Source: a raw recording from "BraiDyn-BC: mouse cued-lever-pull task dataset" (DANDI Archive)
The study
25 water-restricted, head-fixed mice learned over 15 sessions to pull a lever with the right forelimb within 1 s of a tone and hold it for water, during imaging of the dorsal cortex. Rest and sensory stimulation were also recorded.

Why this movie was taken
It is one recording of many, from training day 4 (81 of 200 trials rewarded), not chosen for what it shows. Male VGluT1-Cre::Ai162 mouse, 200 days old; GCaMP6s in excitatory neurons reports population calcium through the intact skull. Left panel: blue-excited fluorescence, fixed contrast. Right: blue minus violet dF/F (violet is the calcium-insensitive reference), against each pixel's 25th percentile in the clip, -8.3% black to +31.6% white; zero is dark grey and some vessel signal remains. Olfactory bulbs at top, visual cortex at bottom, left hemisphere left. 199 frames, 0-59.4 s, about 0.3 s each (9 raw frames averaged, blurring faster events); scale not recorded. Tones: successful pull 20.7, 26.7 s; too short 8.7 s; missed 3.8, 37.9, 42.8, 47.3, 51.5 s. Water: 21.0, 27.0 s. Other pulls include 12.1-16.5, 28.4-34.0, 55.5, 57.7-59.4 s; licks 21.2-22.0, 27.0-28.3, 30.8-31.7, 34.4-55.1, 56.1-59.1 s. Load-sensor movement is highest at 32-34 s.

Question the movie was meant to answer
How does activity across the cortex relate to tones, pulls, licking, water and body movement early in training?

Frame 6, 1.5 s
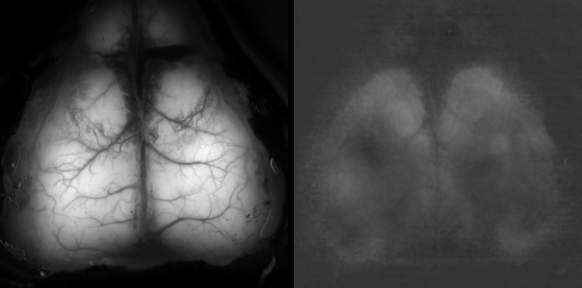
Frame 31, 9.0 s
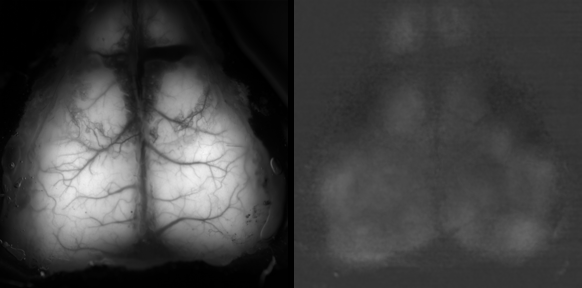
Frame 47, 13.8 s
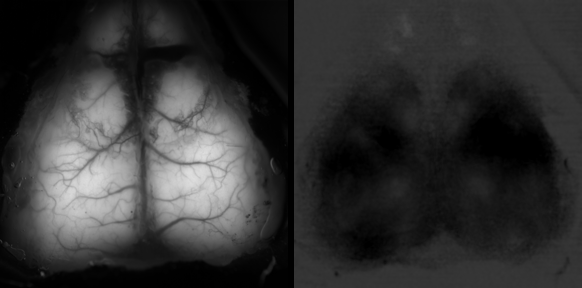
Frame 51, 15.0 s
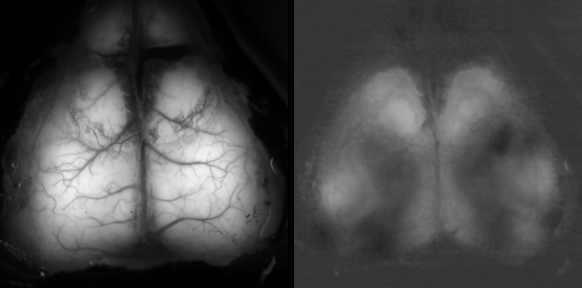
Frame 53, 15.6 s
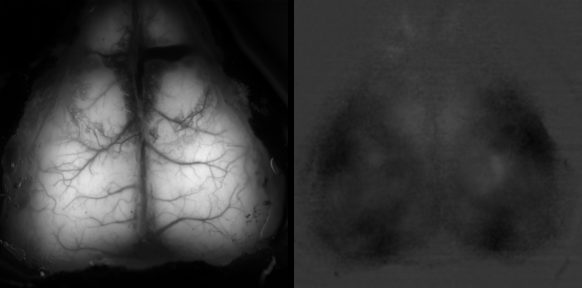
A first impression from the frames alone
One right forelimb-like patch swings further than its surroundings in both directions, deepest in quiet phases and most persistent in the late lick bout. Seen: a small round patch at nearly the same place on the right stands out at 1.5 and 3.3 s. It stays below its surroundings at 15.0 and 18.6 s and lies in or beside the deepest trough at 13.8, 23.7 and 25.2 s. It is then the most persistent focus from about 35 to 54 s and a lone survivor at 49.2 s. The notes treat the suppressed and active phases separately. Inference: this may be one module with its own control, such as left-paw input when the paw is used and active suppression when it is still. The task paw is the right one, so right-cortex dominance is unexpected. A local optical factor (thin bone, a vessel, high expression) could also enlarge swings here.

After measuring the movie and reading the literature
Right forelimb-like patch departs both ways from surroundings
In one minute of imaging from one mouse, a spot in the right touch cortex, probably serving the left front paw, was at times brighter and at times darker than its neighbours and stayed bright through one long licking bout; ordinary paw-related activity would explain it, but the paw itself was never checked.

The test that would settle the cause, left-paw tracking with forepaw mapping, could not be run. What follows is one clip of one mouse.

A compact spot in right anterior somatosensory cortex differs from its surroundings, and the early bright, early dark and late bright patches share one site within a few pixels; the troughs at frames 79-85 lie anterior to it. Its local fluctuation is at the 99.5th percentile of cortex, against the 89th for its mirror.

The notable feature is sign. The spot exceeds its ring at 1.2-3.6 s (2.0 vs 0.6 %), falls below at 14.7-20 s (-1.8 vs +0.7 %), and stays above during the long lick bout (15.5 vs 10.2 %). Right exceeds left in 9 of 9, 0 of 18 and 61 of 66 frames. None of 359 cortical sites repeats this sequence as strongly, but the epochs were chosen after looking, and 14 of 359 have equal two-way swings when epochs are free.

Right dominance is not general: 31 of the first 90 frames, 2 of 5 lick bouts, and no right excess of swing in 2 of 2 rest movies of this mouse. Sign reversals occur there too, on both sides. Trough depth is not special once clipping and the mirror are considered.

Could processing have produced it? In part. Bright raw signal and subtraction enlarge swings: violet swings are enlarged, the stated refutation test, and supply 2.7 of 5.0 % of the late contrast. But that part is nearly bilateral, while blue alone carries the right bias and the sign change. A fixed gain cannot reverse sign, and rest movies share the bone. Violet was reconstructed from 8-bit panels and blue saturates near 35 s, so shares are uncertain. Averaging nine frames blurs fast events but would not move sign over seconds; the one-minute excerpt sets the baseline and leaves one long bout dominating every lick statistic.

The patch rises locally in 4 of 5 lick bouts, the mirror in 5 of 5; both also rise after two of four lick-free pulls. So a bilateral lick- or movement-related signal is clear, and a left-paw contribution is a plausible addition: the left paw sits on a fixed rest, the right on the lever. Active suppression is not shown.

Limb modules fluctuating separately (PMC7026117), limb S1 tracking movement state with variable laterality (PMC10986998, a check, the nearest), limb S1 around lever pulls (PMC9671502) and contralateral paw responses (PMC10097678) are known. The source notes SSpul above baseline after reward. What remains new is one lateralised instance, of modest interest, testable with the dataset's forepaw tracking.

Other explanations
1. Bilateral licking, reward or arousal state of forelimb cortex, without special left-paw use: about 0.3. For: mirror rises in 5 of 5 lick bouts; lick-correlated forelimb-zone foci in 2 of 3 other mice (r about 0.6), weak in the third (0.17-0.29). Against: right/left opposite signs at 1.2-3.6 and 14.7-20 s, and 61 of 66 frames right-dominant later.
2. Fixed optical gain (thin bone, high expression), about 0.08 as main cause; partial contributor. For: very bright raw site (0.87 of maximum), gain slope 1.23. Against: cannot put the patch above the ring at 1.2-3.6 s and below it at 14.7-20 s with the ring about +0.6 both times; ring explains 33% of the difference variance; no right excess in 2 of 2 rest movies.
3. Correction artefact, about 0.1 as main cause; partial contributor. For: the first reader's refutation criterion is met in part: violet swings are enlarged (1.41-1.48) and violet supplies 2.7 of 5.0 % late contrast. Against: the violet part is nearly bilateral (-2.7, -2.3), blue is right-biased (+2.3, +0.6), and blue alone changes sign.
4. Dedicated module with active suppression: about 0.07. For: one sustained under-activation, 17.4-21.0 s. Against: loss of drive suffices; excitatory-cell calcium cannot separate the two; both sides show such runs.

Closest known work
NEAREST: PMC10986998 (opened at keywords): forelimb and hindlimb S1 contribute most to separating rest from locomotion in cortex-wide calcium imaging, with laterality attributed to individual differences. Same area, state dependence and variable laterality; no licking, no sign change against surround.
PMC12307678 (source, opened in parts): SSpul slightly above baseline after reward; not lateralised.
PMC9671502 (opened at keywords): right-paw self-initiated lever pulls; limb S1 generally most informative; left and right paw and licks tracked. Differs: pre-movement decoding.
PMC10097678 (opened at keywords): paw stimulation drives contralateral forelimb S1; passive stimuli.
PMC7026117 (opened at keywords): spontaneous forelimb, hindlimb and whisker motifs, positive and negative template correlations; separate limb modules are known.
PMC13609482 (opened at keywords): general relevance only.
PMC12119086, PMC7332290: seen in search, not opened.
LEFT AS NEW: only that one clip shows a one-sided forelimb-zone patch changing sign against its surround and staying high through one long lick bout.

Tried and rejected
Fixed gain as sole cause (rejected). Different early and late sites (rejected for frames 6-63 vs 126-181; the 79-85 troughs do lie anterior). Violet-only artefact as sole cause (rejected). Trough depth as special (not supported). Right dominance as a general property (rejected). Lick-specific rather than movement-related rise (not established: pull-without-lick rises). Lick circular-shift p discarded. Plain mirror (76,144) replaced by fitted, 2.7-degree tilted axis, (74,153); the mirror fit is approximate and could alter left-right numbers. Violet -10% at 35 s discounted for display saturation. Missed tones: no clear local response in 5 of 5 (peak change 0.3-1.5 %).

